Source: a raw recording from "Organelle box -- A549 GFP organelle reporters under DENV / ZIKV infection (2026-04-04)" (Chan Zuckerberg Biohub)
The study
Live A549 human lung adenocarcinoma cells, each well carrying one GFP-tagged organelle marker, were imaged in 3D every 6 h on a spinning-disk confocal under three conditions: uninfected, Dengue virus or Zika virus. The collection lets organelle markers be compared across conditions over time.

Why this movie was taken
It is one of 8 uninfected control fields with the NCLN marker, all from well C1; nobody chose it for what it shows. Left, grey: GFP-tagged NCLN, an endoplasmic reticulum marker, as a maximum projection that may not span the cells' whole depth. Right, grey: label-free phase of the same field, one plane, reconstructed from brightfield. No virus was added to this well. Five frames, at 0, 6, 12, 18 and 24 h after the first frame; 0.352 µm per pixel. Cells can move, divide or detach unseen between frames. Fluorescence is reduced in size and shown with gamma 0.7 at fixed contrast; the brightest parts can saturate. Bleaching, drift and focus are not corrected. Fields of one well may overlap and are not independent replicates.

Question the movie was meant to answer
In uninfected cells, what do the NCLN signal and the cells' number, shape and arrangement look like over 24 h, and does anything change, as a baseline for the infected wells?

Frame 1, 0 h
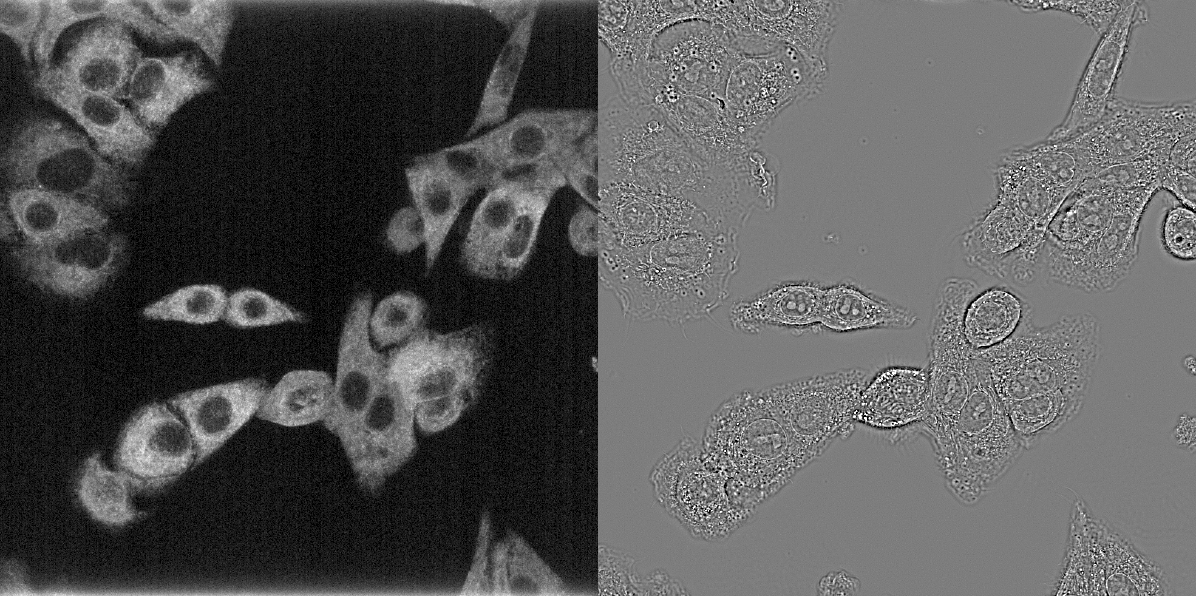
These A549 cells are lung adenocarcinoma cells that adhere, crawl and divide as loose epithelial islands, and each carries GFP on NCLN (nicalin), a membrane protein of the endoplasmic reticulum. From other work, nicalin sits with TMEM147 and NOMO in a complex that joins the ribosome-bound translocon and helps insert multi-spanning membrane proteins (PMC9630114, PMC7505659). Dengue and Zika viruses translate their polyprotein at this membrane and remodel it into replication compartments, so the uninfected ER needs a baseline.

At 0 h the ER fills the thicker cytoplasm as a fine, continuous haze, densest around the nuclei and fading before the flat margins end: roughly a fifth of the area the cells cover in phase, mostly thin lamellae, shows little NCLN. The nuclei exclude NCLN. Individual tubules and sheets are not resolved. Signal differs between neighbours, probably through expression level and cell thickness, since compact cells stack more ER in projection.

The culture is subconfluent, with islands separated by bare substrate. An isolated, mirror-image pair joined at a narrow contact is probably two recent daughters, although its division was not seen. Several cells are rounded with strong phase edges; one, linking two groups, has a small, irregular NCLN-poor centre instead of a smooth nucleus, which could reflect mitosis, nuclear deformation or early damage. Some cells at the upper-left island contain refractile vesicles, perhaps lipid droplets or vacuoles.

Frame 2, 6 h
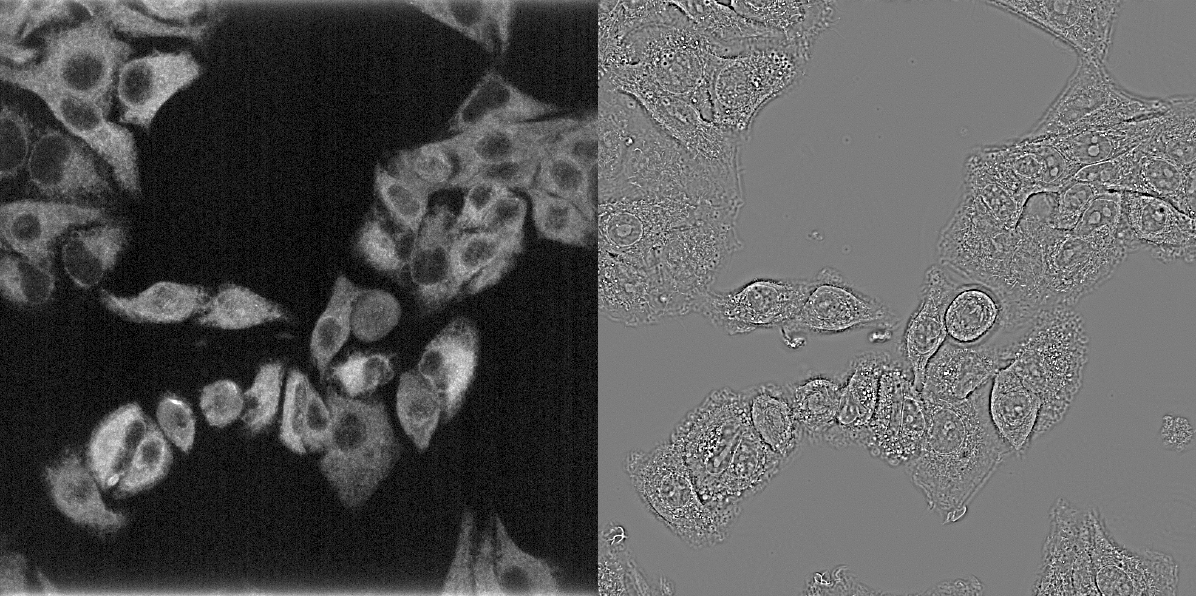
The cells are still growing and rearranging, with no broad ER change. The lower chain now holds several more compact, narrow cells between its two groups, where one rounded cell with an NCLN-poor centre had linked them. Divisions between frames probably contributed, which would favour mitosis for that cell, but crawling neighbours could also have moved in and lineages cannot be traced. The right-hand island has spread, and its flat margin now meets the central group, consistent with lamellipodial crawling and renewed cell-cell contact.

The mirror-image pair stays joined, with one tail reaching the left island. NCLN now fills in over its nuclei, probably from ER above or below them in the projection. The same may explain the round cell's uniform disc, although mitosis remains possible.

Two compact cells carry bright NCLN crescents at one edge, perhaps locally stacked ER. With no virus added, such local brightening and rounding belong to the baseline.

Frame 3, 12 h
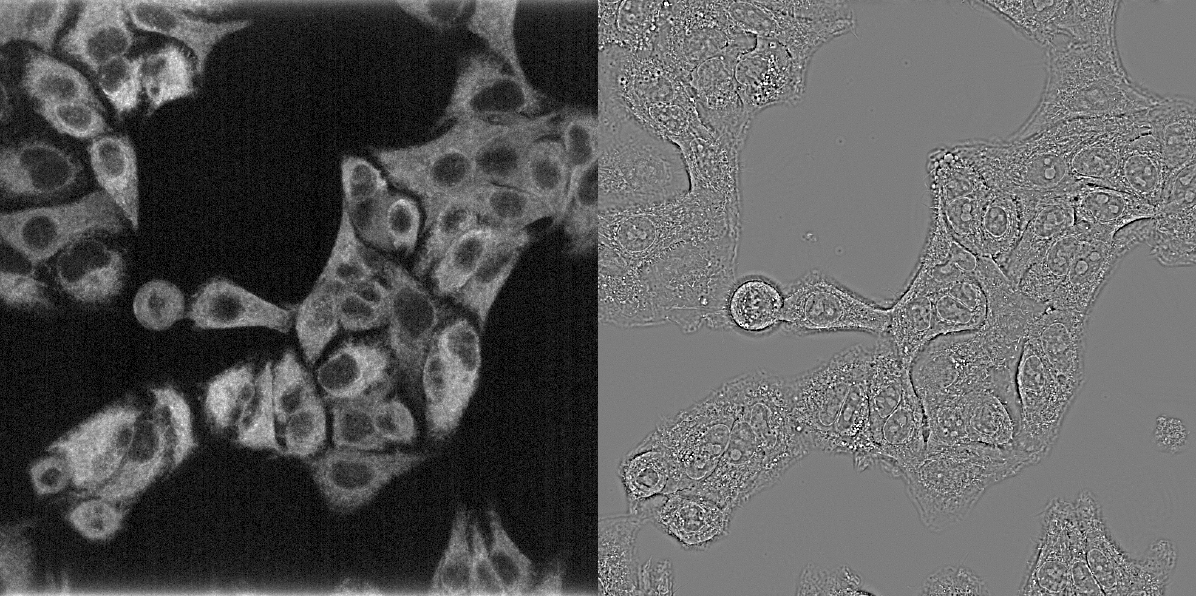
The islands are knitting into one sheet while some cells probably keep cycling. The central group now joins the upper-right island along a continuous margin, and the lower chain has flattened into a broad, connected band, as expected when A549 cells spread and re-form contacts. The isolated pair now bridges the left and central islands.

Its partners no longer mirror each other. One has stretched a tail to the central group, and its nucleus again excludes NCLN, supporting ER above or below it as the cause of the earlier fill-in. The other, or a cell that replaced it, is rounded, with ER surrounding a small, irregular NCLN-poor centre. This is probably mitosis, since in other cells the spindle and chromosomes sit in a zone that excludes ER (PMC9066052), but detachment or damage could look similar.

The round cell near the central group is gone. Close by, an oval outline holds two NCLN-poor halves split by a thin NCLN-positive line, perhaps two daughters pressed together or one binucleate cell. Two small, refractile cells now sit where the lower-left group ended in one flatter cell, possibly daughters too.

The thin, bright edge crescents of 6 h are no longer evident, so such ER accumulations can be transient without virus. One lower-left cell, however, now packs a broad band of dense ER beside its nucleus. Elsewhere NCLN remains diffuse and cytoplasmic.

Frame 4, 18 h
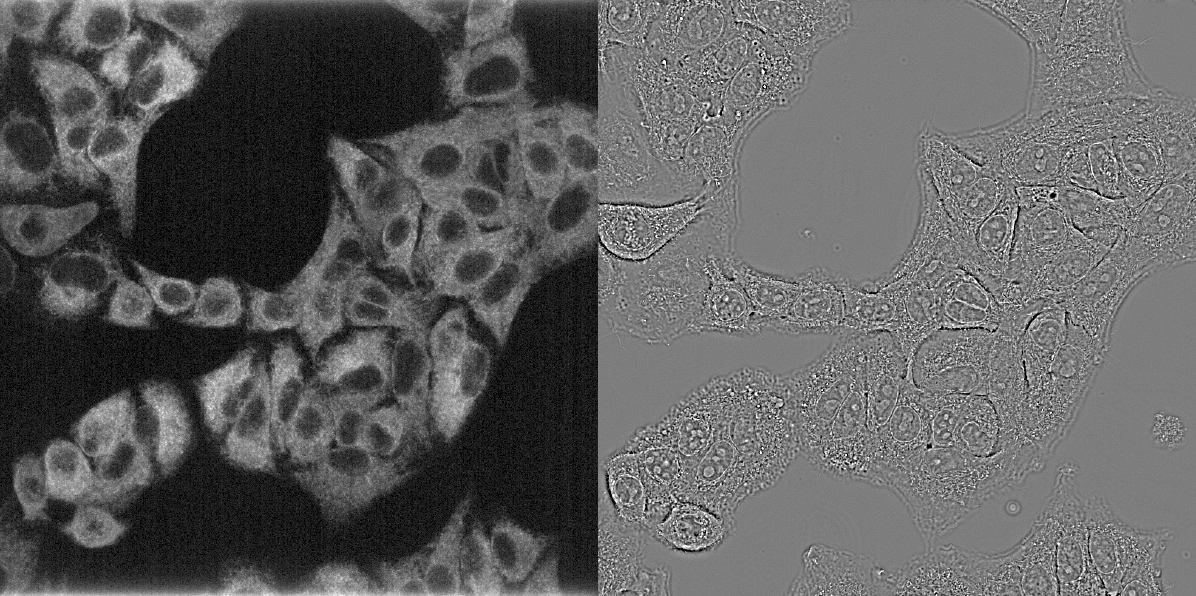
The cells are still proliferating and closing the sheet. Where a rounded cell and its tapered partner bridged the left and central islands at 12 h, four compact cells now form a continuous chain with interphase-like nuclei that exclude NCLN to varying degrees. The round cell very probably divided, which strengthens the mitosis reading over detachment or death. Four cells would fit both partners dividing, but a neighbour could also have crawled in. The daughters' ER again surrounds their nuclei, as expected once the nuclear envelope re-forms.

At the left island, a flat cell appears to have retracted into a smooth teardrop with strong phase edges, possibly before mitosis or through lost adhesion. The bottom-right island has spread along the substrate, and a flat cell of the lower group has advanced until its thin tip touches that island. This first bridge is visible in phase but carries almost no NCLN, as expected if thin leading margins hold little ER.

The paired NCLN-poor halves by the central group persist, so they are not a brief late-division stage.

NCLN remains diffuse elsewhere. The lower-left cell with dense ER beside its nucleus at 12 h still carries it, so uneven ER packing can persist without virus.

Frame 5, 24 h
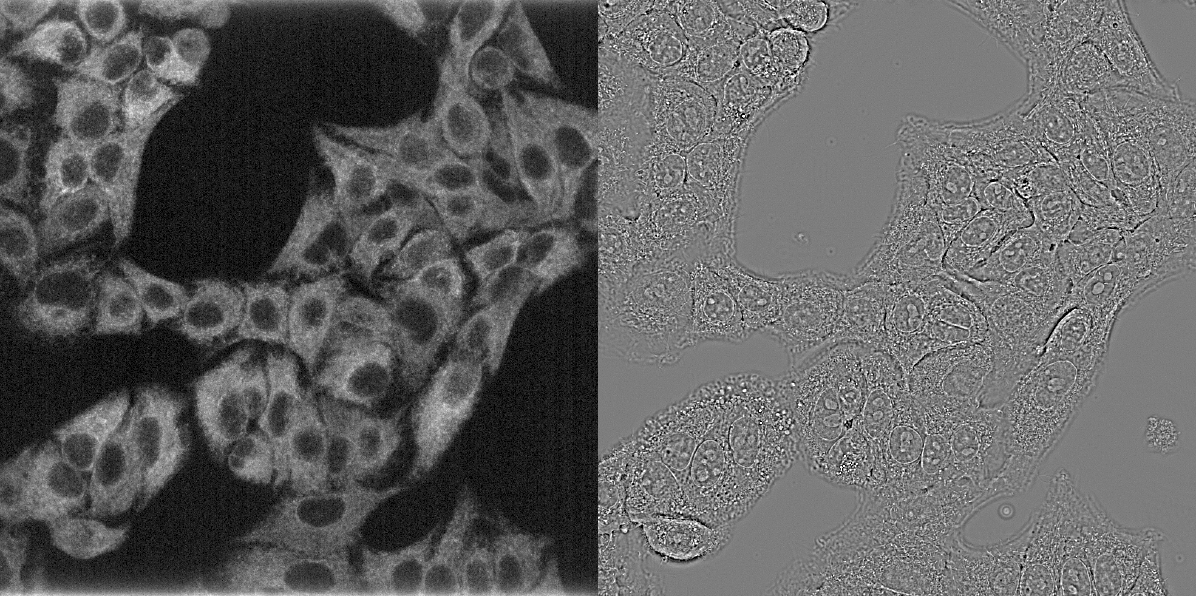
The cells have spread further and linked more islands, while the ER keeps its diffuse cytoplasmic pattern. The thin contact between the lower group and the bottom island has widened into a broad bridge: a flat cell with an oval, NCLN-poor nucleus and ER-filled cytoplasm now lies across it, leaving a small pocket of bare substrate, as expected for lamellipodial crawling. In the bridge to the left island, the compact cells persist and several nuclei now exclude NCLN more clearly. This fits cells flattening after division, with less ER above and below each nucleus.

In the lower-left group, the cells have broadened and the dense ER beside one nucleus is less lopsided, so such packing probably follows cell shape. The teardrop at the left island is no longer evident. It may have re-spread, divided or moved, so its fate is unresolved. Two rounded neighbours now sit at the free edge of the upper-left island, where brighter, vesicle-laden cells had been, possibly recent daughters, while a small cell below the lower-left group remains strongly refractile and has not visibly divided.

One lower-group cell has several small NCLN-poor compartments, perhaps a lobed nucleus or vacuoles. For this field, the 24 h baseline is proliferation, from about 35 to 70 countable cells since 0 h, with spreading and local ER unevenness but no culture-wide ER reorganization.

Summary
These A549 cells combine proliferation, crawling and re-formed cell-cell contacts to turn scattered islands into a connected sheet. NCLN, an ER membrane protein of the translocon machinery, shows the ER filling the thicker cytoplasm around dark nuclei.

At 0 h the islands were separated by bare substrate. By 6 h the lower chain held more compact cells, and the right-hand island reached the central group. By 12 h these groups shared a margin, and one cell of the bridging pair had rounded, with ER around a small, irregular NCLN-poor centre. By 18 h four compact cells occupied that bridge, so division is very likely, although none was caught directly. The lower group first touched the bottom island at 18 h by a thin tip, which became a broad bridge by 24 h, still leaving bare pockets. Countable cells rise from about 35 through 54 at 12 h to about 70. The field slid by only about 10 µm, so few entered that way, though some may have crawled in. ER density followed cell shape, and its overall pattern stayed the same.

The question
NCLN stays a diffuse cytoplasmic signal that largely excludes nuclei in all five frames, with brighter compact cells, transient crescents (6 h) and dense ER beside some nuclei (12 and 18 h). Cell number roughly doubles and the area covered grows from about 53% to 77%, as islands join. Some cells round up in every frame without virus. Mean NCLN signal over the area it covers falls by about 16%, and by 11–15% in two other fields of this well, so a modest dimming belongs to the baseline; flattening, lower NCLN or bleaching could each cause it.

The movie answers clearly for cell arrangement in this field, but only partly for the ER. Tubules and sheets are unresolved, and bleaching and focus limit intensity comparison. Six-hour gaps hide divisions and cell fates. One field cannot show the variation between wells, and there are no infected cells here to compare.

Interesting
1. The lower-left and lower groups look continuous in phase at 12–24 h, yet an NCLN-poor gap separates them, narrowing by 24 h. Thin lamellae may hold little ER, or the projection may miss the cell base. The gap is clear but its cause uncertain. A membrane dye with a full z-stack would decide.

2. Rounding is probably not always mitotic. A cell by the central group is round at 0 h with an interphase-like nucleus and still appears round at 6 h, and a refractile cell below the lower-left group persists from 12 to 24 h. Weak adhesion or stress could explain this, if these are the same cells. Two NCLN-poor halves lie near the first cell's place from 12 h on, so it may have divided late. I am moderately sure. Imaging every 10 min with a histone marker and a death dye would test it.

3. The large gap beside the bridge has smooth, concave margins at 18–24 h. It stays open, but its visible part shrinks by about 15% in those 6 h. In other epithelia, concave edges close by contractile actomyosin cables and carry sheet-like ER (PMC12527913), so tension may shape this one. This is a guess. Imaging F-actin and myosin, then cutting the edge with a laser or inhibiting ROCK, would test it.

